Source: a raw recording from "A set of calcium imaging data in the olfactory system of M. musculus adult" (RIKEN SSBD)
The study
In vivo two-photon GCaMP imaging at several levels of the adult mouse olfactory system, from sensory neurons to mitral/tufted cells, comparing activity during nasal airflow and during odors at several dilutions.

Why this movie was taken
It is one trial of a concentration series (a blank and mixture dilutions from 1:300 to 1:8100); this is the 1:300 trial. The mouse is living and tracheotomized, with artificial sniffing, one cycle per 0.6 s (inferred). GCaMP3 reports calcium in mitral/tufted cells, inferred to be dendrites in glomeruli. The odor is a mixture containing guaiacol; name and dilution are inferred from the file label, proportions unknown. Both panels show the same 509 x 24 µm strip, 0.66 µm per pixel. Top: gray fluorescence, lightly smoothed. Bottom: dF/F against the mean of 48-53 s, 4 µm blur: black no change, red +30%, yellow +80%, white +150% or more, blue -25%, cyan -50%. Frames are 0.106 s apart, each the mean of 3 scans, covering 48.0 to 69.8 s of a 73 s recording. Odor onset was not recorded; about 55 s is inferred from sampled trials of the series. Detector offset, motion and bleaching are uncorrected.

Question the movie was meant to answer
Does calcium in this strip change around the presumed odor time, and if so where, when and in which direction?

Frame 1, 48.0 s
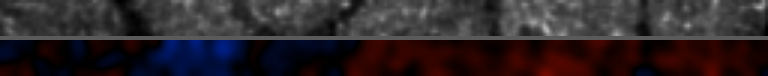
The strip probably crosses about six glomeruli, where sensory axons carrying one type of odorant receptor excite the apical dendritic tufts of a small group of mitral/tufted cells. GCaMP3 in those cells fills finely mottled neuropil territories roughly 65-100 µm wide, as expected for mouse glomeruli; the dark gaps between them are probably unlabelled periglomerular cell bodies or vessels. Calcium enters the tufts with synaptic drive and dendritic spikes, while local interneurons, known from other work, can suppress them. Tracheotomy separates nasal airflow from breathing, so each artificial sniff delivers air, and later odor, at a set time. Airflow alone can drive some sensory neurons, so baseline need not be silent. The strong 1:300 mixture will test which glomeruli are excited, suppressed or unaffected.

The tufts are now in their pre-odor state, with small differences between glomeruli. Numbering along the strip so that the lowest is glomerulus 2, its calcium sits only about 7% below its own 48-53 s mean; 1 and 3 are near their means, and 4-6 are about 5% raised. This coherence within territories suggests that each tuft varies as a unit, probably through sniff-locked or spontaneous activity, but one frame cannot reveal a rhythm.

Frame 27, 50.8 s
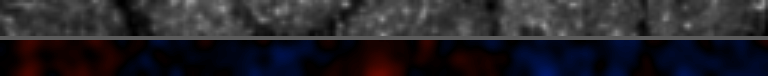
Before the presumed odor time, the mitral/tufted tufts pulse with the artificial sniff, and no lasting response develops. Glomerulus 2 crests about every 0.6 s, at 48.2, 49.4, 50.0 and 50.5-50.6 s among others, and dips in between, so its initial low was one trough of a rhythm. Glomeruli 1 and 4 crest about 0.3 s away from 2, as at 48.4 and 49.1 s, and 3 crests slightly before 2. The swings are small, about 8% either side of the mean in 2 and 4 and 3% in 1, and fill whole glomeruli, as expected if the dendrites in each share input from one receptor type.

Opposite changes in neighbouring glomeruli argue against a uniform brightness change, and the tissue shifts by far less than a micrometre, so motion is an unlikely cause. Airflow probably drives the glomeruli at different sniff phases. Sensory axons and mitral/tufted cells lock to sniffing in other mouse recordings, with projection neurons preferring differing phases [PMC7378796], and local inhibition may help shape the timing. Any odor response must outlast or exceed these swings.

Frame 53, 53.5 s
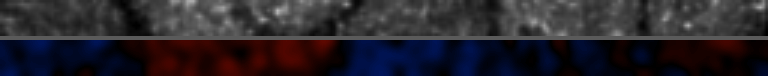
The mitral/tufted tufts are still in their pre-odor state, and the sniff keeps organising their fluctuations. Glomeruli 2 and 3 crest together near 51.2, 51.8, 52.3, 53.0 and 53.5-53.6 s and dip between those times, with 3 leading 2 by about 0.06 s. Glomeruli 1 and 4 move almost oppositely, cresting near 51.4, 52.0, 52.7 and 53.2 s. The spacing is one sniff, and neither its period nor the relative timing has changed since 48 s, so steady airflow drive is the simplest explanation.

Glomeruli 2 and 3 therefore receive similarly timed input, or are parts of one glomerulus, while 1 and 4 peak in another part of the sniff. Glomerulus 5 pulses too, by about 6%, cresting just under 0.1 s after 4, and 6 pulses weakly, by about 2%, close to 3. All glomerulus-wide swings remain within about 10%, with no lasting odor-like response.

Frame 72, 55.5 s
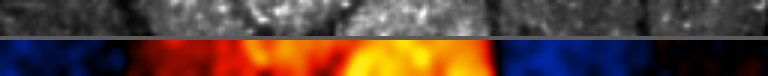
The odor has probably reached the nasal epithelium, because mitral/tufted tufts in some glomeruli abruptly gain calcium. Glomerulus 4 is slightly below its mean at 55.3 s, about 13% above it at 55.4 s and about 65% above at 55.5 s, and 3 reaches about 45%, both far beyond the roughly 10% pre-odor swings. Glomerulus 2 reaches about 20%, twice its earlier swings; the blank trial shows a similar early rise there, so this part need not be odor. The blank's glomerulus 4 rises by only 15-25% at about this time. The rise fills 4 and stops at the gap before 5, with structures in place, so motion cannot explain it. Sensory axons there probably release glutamate, and dendritic depolarization opens calcium channels.

Until 55.2 s the usual 0.6 s sniff rhythm continues. Glomerulus 3 departs from it at 55.3-55.4 s and responds more strongly than 2, weakening the earlier idea that they are one glomerulus.

Glomerulus 5 is about 10% low, but was 8-9% low at 54.8-54.9 s, one sniff earlier, so odor-evoked inhibition is not established. Glomerulus 1 sits about 6% low, at the edge of its range. Glomerulus 6 rose by 8-9% near 54.7 s, before any odor response, and is back at its mean; later sniffs must show whether the excitation lasts.

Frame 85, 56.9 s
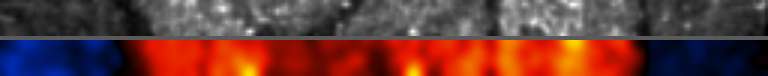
The odor-driven network now splits into differently timed responses. Glomerulus 4's tufts reach about 130% above their mean by 55.8-55.9 s, then fall to roughly 30% by 56.9 s; the blank's glomerulus 4 peaks at only about 30%. Receptor adaptation, sensory-neuron depolarization block or inhibition of glutamate release could cause this rapid decline. Glomerulus 2 now clearly exceeds the blank: calcium peaks at 55.8 and 56.5 s, at about 75% and 65%, with values near 30% at 56.2 and 56.8 s, matching the 0.6 s sniff. Glomerulus 3 is down to about 13% at 56.5 s while 2 is high, so they now look like separate units.

Glomerulus 5 first deepens to about 15% below its mean at 55.9 s, then turns patchily positive at 56.2-56.3 s and reaches about 40% by 56.9 s. Probably early lateral inhibition or lost airflow drive gives way to slower-recruited sensory input; rebound is also possible.

Glomerulus 1 drops to about 9% below its mean and loses its sniff rhythm. That abrupt, flat step is absent from the blank and points to suppression or lost airflow drive, not slow drift. Glomerulus 6 is about 4% low.

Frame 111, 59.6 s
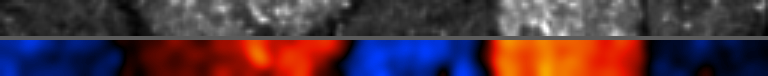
The glomeruli now separate into transient, rhythmic and sustained responses. Glomerulus 4's early burst turns into suppression: calcium nears baseline by 57.3 s, falls below it by 57.6 s and sinks to about 17% low, while its sniff rhythm all but disappears. Its sensory neurons may be adapted or in depolarization block, losing airflow drive too, or inhibition may hold the tufts down. In other mice, suppressed mitral/tufted calcium nearly always came with reduced glutamate input [PMC8059884], which favours a loss of sensory drive. One small spot, perhaps a single dendrite or cell, clears about a second more slowly.

Glomerulus 5 instead stays excited and strongly sniff-locked, swinging between about 40% and 65% each cycle, with crests near 57.5, 58.2, 58.8 and 59.4 s, favouring sustained input over brief rebound.

Glomerulus 3 remains sniff-locked, from about 5-10% at its lows to 30% or more at its highs. Glomerulus 2 is high at 58.3 s when 3 is low, so they follow different sniff phases; 2's crests fall from about 50% to 20%, probably by adaptation or inhibition.

Glomerulus 1's steady 9% deficit, still without a rhythm, strengthens the case for suppression; 6 stays near baseline.

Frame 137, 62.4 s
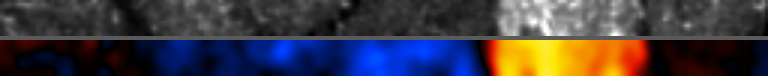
The network changes abruptly between 61.4 and 62.2 s, when glomeruli 2 and 3 lose their excitation and 1 is released from suppression. Until then 2 and 3 keep opposed timing: 2 is higher at 60.1 s and 3 at 61.0 s. Glomerulus 3 is about 30% up at 59.6 and 61.4 s, but by 62.0 s it is slightly below its mean and by 62.4 s about 13% low with no clear rhythm. Glomerulus 2, already reduced to crests near 20%, is about 7% low by 62.4 s. Glomerulus 1 climbs from 8% low at 61.4 s to its mean or just above by 62.2-62.4 s, favouring reversible suppression over drift.

Three glomeruli changing together in opposite directions points to odor offset more than to adaptation of each input. The timing agrees within a few tenths of a second at all four dilutions, as a fixed odor pulse of about six seconds would predict.

Glomerulus 5's tufts stay excited, swinging between about 32% and 66% above their mean, with one of their highest crests at 62.4 s, so continued input, perhaps from lingering odor or slow sensory neurons, is likelier than passive indicator decay. Glomerulus 4 remains about 19% low and nearly flat; 6 shows no clear response.

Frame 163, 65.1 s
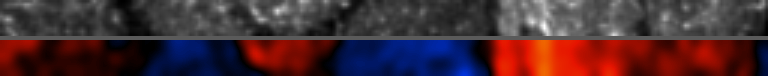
Glomerulus 6's mitral/tufted tufts show a late excitation, beginning about 7.5 s after the first odor response and about 1 s after 2 and 3 lost theirs. Calcium is at baseline at 62.8 s, about 15% above its mean at 63.0-63.1 s and 24% by 64.2 s, then pulses each sniff between about 12% and 24%. Both crest and rhythm exceed anything glomerulus 6 did before the odor. Glomerulus 5 was brighter when 6 was silent, so spillover is unlikely. The blank shows no such rise, while all three weaker dilutions do. Slow odor access, release from inhibition or rebound after odor offset could each explain it.

Glomerulus 3 stays 10-15% low until 63.1 s, then resumes sniff swings with crests near 15%, as if airflow drive were returning; its lows are highest along a curved band. Glomerulus 2 keeps a rhythm around a depressed level, from about 13% low to its mean. Glomerulus 1's rhythm returns from about 63.3 s, with crests of 7-10%, slightly above its earlier range.

Glomerulus 5 is weaker at 64.2 s than at the matching phase at 62.4 s, about 45% against 65%, consistent with slow decline. Glomerulus 4 shows its first small sniff ripples from 64.5 s and eases from 20% to about 11% low by 65.1 s.

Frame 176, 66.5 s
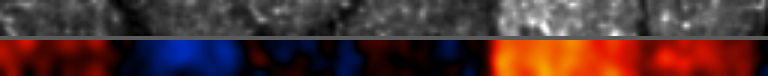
The airflow rhythm is returning to the tufts that the odor had suppressed. Glomerulus 4 is about 13-15% low at 65.5 and 66.1 s, but eases to 5% low at 65.8 s and reaches its mean or slightly above at 66.3-66.4 s. Each crest is higher than the one a sniff before, so this is probably real recovery as receptor adaptation, depolarization block or inhibition wears off.

Glomerulus 2 alternates the opposite way, near its mean at 65.6 and 66.1 s and 4-11% low otherwise, so its depressed level persists. Glomerulus 1 falls when 4 falls, so the pre-odor pairing of 1 with 4, opposite 2, has reappeared; its crests now reach 9-16%, beyond its pre-odor swings.

Glomerulus 5's tufts stay excited, swinging between about 22% and 50% once per sniff, with crests near 65.4, 66.0 and 66.5-66.6 s; input is therefore still arriving. Glomerulus 6 pulses between roughly 12% and 31% above its mean, strengthening the case for lasting late excitation. Glomerulus 3 cycles between its mean and about 14% high.

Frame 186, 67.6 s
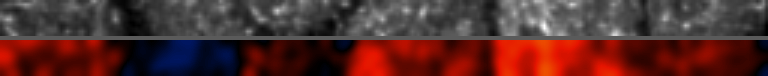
Glomerulus 4's mitral/tufted tufts have regained their airflow rhythm and begun to exceed it. Their calcium crest climbs from about 5% above the mean at 66.4 s to 13% at 67.0 s and 18% at 67.6 s, beyond the roughly 10% crests before the odor. Troughs also shallow, from about 9% low at 66.7 s to 3% low at 67.4 s. Recovery probably continues as sensory neurons regain responsiveness or inhibition wanes.

Glomerulus 1 crests with 4, at about 15%, while 3 peaks between those crests, at 66.7 and 67.4 s. Glomerulus 2 peaks at about the same time as 3, so their pre-odor pairing is re-emerging after the opposed timing during the odor. Its crests only reach the mean, however, so its depression persists.

Glomerulus 5 stays excited, between about 26% and 52%. Glomerulus 6 dips to about 11% at 67.0 and 67.6 s but returns to 28% at 67.3 s, so its late excitation is sniff-modulated, and the current low need not mean it is ending.

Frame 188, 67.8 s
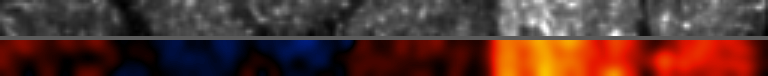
Within a third of one sniff, the mitral/tufted tufts pass from one group's crest to another's. Calcium in glomeruli 1 and 4 falls from about 15% to 7% above the mean, while 5 rises from roughly 27% to 46% and 6 from 11% to 27%. The opposite changes meet at the dark gap between 4 and 5 with structures in place, so motion is an unlikely cause.

Glomerulus 6 therefore rebounds as the last note allowed; its high here, about one cycle after that at 67.3 s, supports lasting, sniff-modulated excitation. Glomerulus 5 is already higher at 67.7 s, whereas 6 rises mainly by 67.8 s, which fits an input arriving slightly later. Glomerulus 5's value is below the 52% crest at 66.6 s but equals the last one, so any waning of its drive is slow.

Glomerulus 3 slips from about 6% above its mean to about 4% below. This trough resembles those at 66.6 and 67.2 s, so it gives no separate sign that its post-odor elevation is fading. Glomerulus 2 remains low, at about 9% below its mean at 67.7 s.

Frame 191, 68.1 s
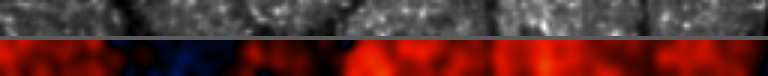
Glomeruli 1 and 4 pass through a trough and fire their next airflow burst together, completing about one 0.6 s sniff since their crest at 67.6 s. In glomerulus 4's mitral/tufted tufts, calcium falls from about 7% above its mean to the mean by 67.9 s, stays there, then jumps to about 23% within about 0.1 s. The earlier fall took about three times longer, fitting a synchronous volley of sensory input followed by slower calcium clearance and GCaMP3 decay. Its trough at the mean, against 3% low at 67.4 s, extends its recovery.

Glomeruli 2 and 3 rise in the gap between those crests, at 67.9-68.0 s, strengthening their re-emerging pairing. Glomerulus 2 slightly exceeds its mean, so its depression may be easing, and is only just below it by 68.1 s. Glomerulus 3 regains about 10%.

Glomerulus 5 sinks from roughly 46% to 22%, slightly below its low at 67.6 s. Glomerulus 6 first edges up to about 30%, then eases to 18%.

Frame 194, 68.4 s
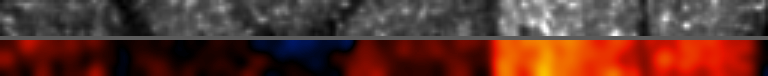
Late input now drives glomeruli 5 and 6 while the sniff burst in 1 and 4 dies away, so one airflow cycle reaches different mitral/tufted groups in sequence, as it did before the odor. Glomerulus 4's tufts peak at about 29% above their mean at 68.2 s, then ease to 11% by 68.4 s. Glomerulus 5 rises from about 28% to 41% between 68.2 and 68.3 s, roughly 0.2 s after 4's jump, and edges to 45%.

Glomerulus 6 rises over the same frames, from about 16% to 26% and then 30%; the two overlap, though 6 was still falling when 5 began to climb at 68.2 s, so the slight lag seen at 67.8 s persists. Both match their values one sniff earlier, which weakens the case for 5's steady waning and suggests that drive outlasts the early burst by over 12 s.

Glomerulus 2 is lowest at 68.2-68.3 s, about 7% below its mean, then passes it slightly by 68.4 s while 3 is patchily just below. Their pairing is therefore loose, with 2 recovering slightly earlier in the sniff.

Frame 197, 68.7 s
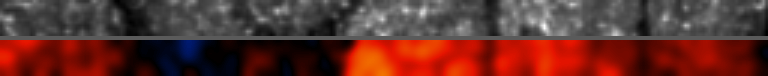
Glomerulus 4's mitral/tufted tufts push further beyond their pre-odor rhythm. Their calcium bottoms out just above its mean at 68.5 s, edges to 13% by 68.6 s, then jumps to about 34% by 68.7 s, already above the 29% crest of the previous sniff and more than three times the pre-odor crests. The rise fills the glomerulus with structures in place, so motion is unlikely. Successive crests have grown since 66.4 s, suggesting that sensory drive is strengthening beyond airflow alone. Neurons leaving depolarization block may again respond to residual odor, or rebound and waning inhibition may amplify the volley; these crests cannot decide. Glomerulus 1 rises with 4, but only to about 17%.

Glomeruli 2 and 3 peak between those bursts, 2 at 68.5 s and 3 at 68.5-68.6 s, keeping their loose pairing. Glomerulus 2 slightly exceeds its mean before slipping to about 2% below, so its depression is still easing.

Glomerulus 5 falls from roughly 45% to 24% and 6 from 30% to 16%, as their later drive ends for this cycle.

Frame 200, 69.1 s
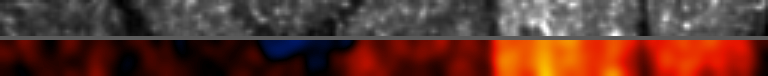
The same two-stage airflow sequence repeats: glomeruli 1 and 4 lose their burst as late input reaches 5 and 6. Glomerulus 5's mitral/tufted tufts step from about 32% to 43% above their mean between 68.8 and 69.0 s, again roughly 0.2 s after 4's jump, and edge to 46%. Glomerulus 6 steps with 5 to about 30%. Both match their previous crests, so their drive shows no sign of ending.

Glomerulus 4 holds about 34% at 68.8 s, then drops to roughly 13% by 69.1 s, about where its smaller previous burst ended. Most of its overshoot is therefore a stronger volley within the sniff, although its latest trough, 4% above the mean, shows that its floor is creeping up as well. Opposite changes across the 4-5 gap, with structures in place, argue against motion.

Glomeruli 2 and 3 reach about 6-7% low together near 69.0 s; 2 then regains its mean while 3 stays patchily at or just below its own, supporting 2's earlier recovery. Averaged over whole sniffs, glomerulus 3 has slid from about 8% above its mean at 65 s to near 1%, so its post-odor elevation is fading.

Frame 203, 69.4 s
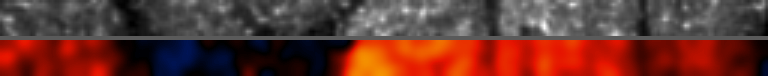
Glomerulus 4's overshoot repeats and grows on the next sniff, so it is not a single chance burst. Its mitral/tufted tufts stay near 8% above their mean at 69.2 s, then climb to roughly 26% at 69.3 s and 41% by 69.4 s, exceeding the 34% crest at 68.7 s. Sensory drive therefore probably remains stronger than before odor, through recovered responsiveness to residual odor or reduced inhibition; the repeat does not separate these. The gain is largest on the side facing glomerulus 3, about 50% against 38% farther away, perhaps because those dendrites receive denser or stronger input. Glomerulus 1 rises in step, reaching about 19%.

Glomerulus 5 falls from roughly 46% to 25-30%, starting just before 4's burst, and 6 falls from 31% to 16%, so their late drive ends as before. Glomerulus 3 peaks only about 6% above its mean at 69.2 s, highest along the curved band, which supports the fading of its post-odor elevation. Glomerulus 2 also barely exceeds its mean before dropping about 4% below, within its pre-odor swing, so its recovery is nearly complete.

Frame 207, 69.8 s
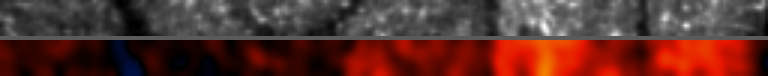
The sniff sequence completes once more, as drive passes from glomeruli 1 and 4 to 5 and 6 and then to 2 and 3. Calcium in glomerulus 4's tufts falls from about 41% above the mean to 14% by 69.7 s, so its stronger volley again largely ends within the sniff, from a slowly rising floor. Glomerulus 5 peaks at about 47% at 69.6 s, highest in a narrow band that may be a few strongly driven dendrites, then falls, while 6 holds about 30% slightly longer.

Glomeruli 2 and 3 switch from about 5% low to 5% high by 69.7 s. Both now swing around their pre-odor means, so 2's depression and 3's elevation have each nearly ended.

Calcium therefore did change around the presumed odor time: 4 burst, then was suppressed and overshot; 5 stayed excited; 2 and 3 responded transiently; 1 dipped and lost its rhythm reversibly; 6 joined late. The blank shows only small, brief rises in 4 and 2, while the other dilutions repeat the main pattern, so odor is the likely cause. Onset was not recorded, and each condition was seen once.

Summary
Sensory axons excite mitral/tufted tufts in each glomerulus, and GCaMP3 reports the resulting calcium, presumably shaped by local inhibition. Before about 55 s, calcium in six territories pulsed with the 0.6 s sniff, within about 10% of its mean. Glomeruli 1 and 4 crested first, then 5, then 6, 3 and 2, consistent with airflow drive at different phases.

At 55.5 s glomerulus 4 burst, peaking near 130% by 55.9 s, then fell below its mean from 57.6 s and nearly lost its rhythm. Glomeruli 2 and 3 were excited at opposed sniff phases until about 61.4-62.0 s. Glomerulus 5 dipped, rose from about 56.2 s and stayed excited to the end. Glomerulus 1 sat about 9% low, without a rhythm, until about 62 s. Glomerulus 6 joined late, from 63.0 s.

From 66.3 s glomerulus 4 regained its rhythm, then overshot, its crests growing from 13% at 67.0 s to 41% at 69.4 s. Glomeruli 1 and 4 kept their original timing, while 5 and 3 crested about 0.1 s later than before the odor.

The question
Yes for timing and direction; odor is the likely cause. Glomerulus 4 is slightly below its mean at 55.3 s and about 65% up at 55.5 s, with 3 at 45%. By 56.9 s glomeruli 2 and 5 are excited and 1 is about 9% low. Direction then depends on glomerulus and time: 4 is suppressed from 57.6 s to about 66 s, by up to 20%, 5 stays raised through 69.8 s, and 6 rises only from 63.0 s. Glomeruli 1, 2 and 3 change together near 61.4-62.2 s, probably at odor offset.

The tissue moves by less than half a micrometre, so motion cannot explain this. In the blank, glomeruli 4 and 2 rise by only about 30% and 25% at the same time, perhaps from the air switch or residual odor, while 1 and 3 keep their rhythms and 6 stays near baseline. The other three dilutions repeat 4's burst and suppression, 1's dip and 6's late rise. Onset was not recorded, and one trial per condition was compared.

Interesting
1. Glomerulus 4 bursts, is suppressed, then overshoots its airflow rhythm. Its sensory neurons may enter and leave depolarization block, or adaptation or inhibition may build and wane. Suppression is no weaker at 1:8100 (about 25% low, against 20% here), so a block caused only by very strong odor is unlikely unless these inputs are already saturated. In other mice, suppressed mitral/tufted calcium nearly always accompanied reduced glutamate [PMC8059884]. The sequence is clear; the cause is uncertain. Image sensory axon terminals and glutamate with still weaker odor, and block GABA-B receptors to separate presynaptic inhibition from changes in the neurons themselves.

2. Glomeruli 2 and 3 crest within 0.06 s of each other before odor; during it 3 follows 2 by about 0.2 s, and later by about 0.1 s. Odor may change their input latency or local inhibition. The same shift appears at 1:900 and 1:2700, so confidence is fairly good, but in the blank 2 crests with 4, so its resting phase is not fixed. Record the sniff trigger and compare phases across repeats and sniff rates.

3. Excitation in glomerulus 5 lasts over 13 s, while 6 joins about 7.5 s after the first response. Late excitation in 5 averages about 36% here and 24% at 1:900 but is gone at the weaker dilutions, which favours lingering odor. Glomerulus 6 rises around odor offset or within about 1.5 s of it in all four odor trials, never in the blank, so offset rebound, release from inhibition or slow receptors are all possible. I am confident that both occur. Measure odor with a photoionization detector, vary pulse length and present guaiacol and the other components separately.

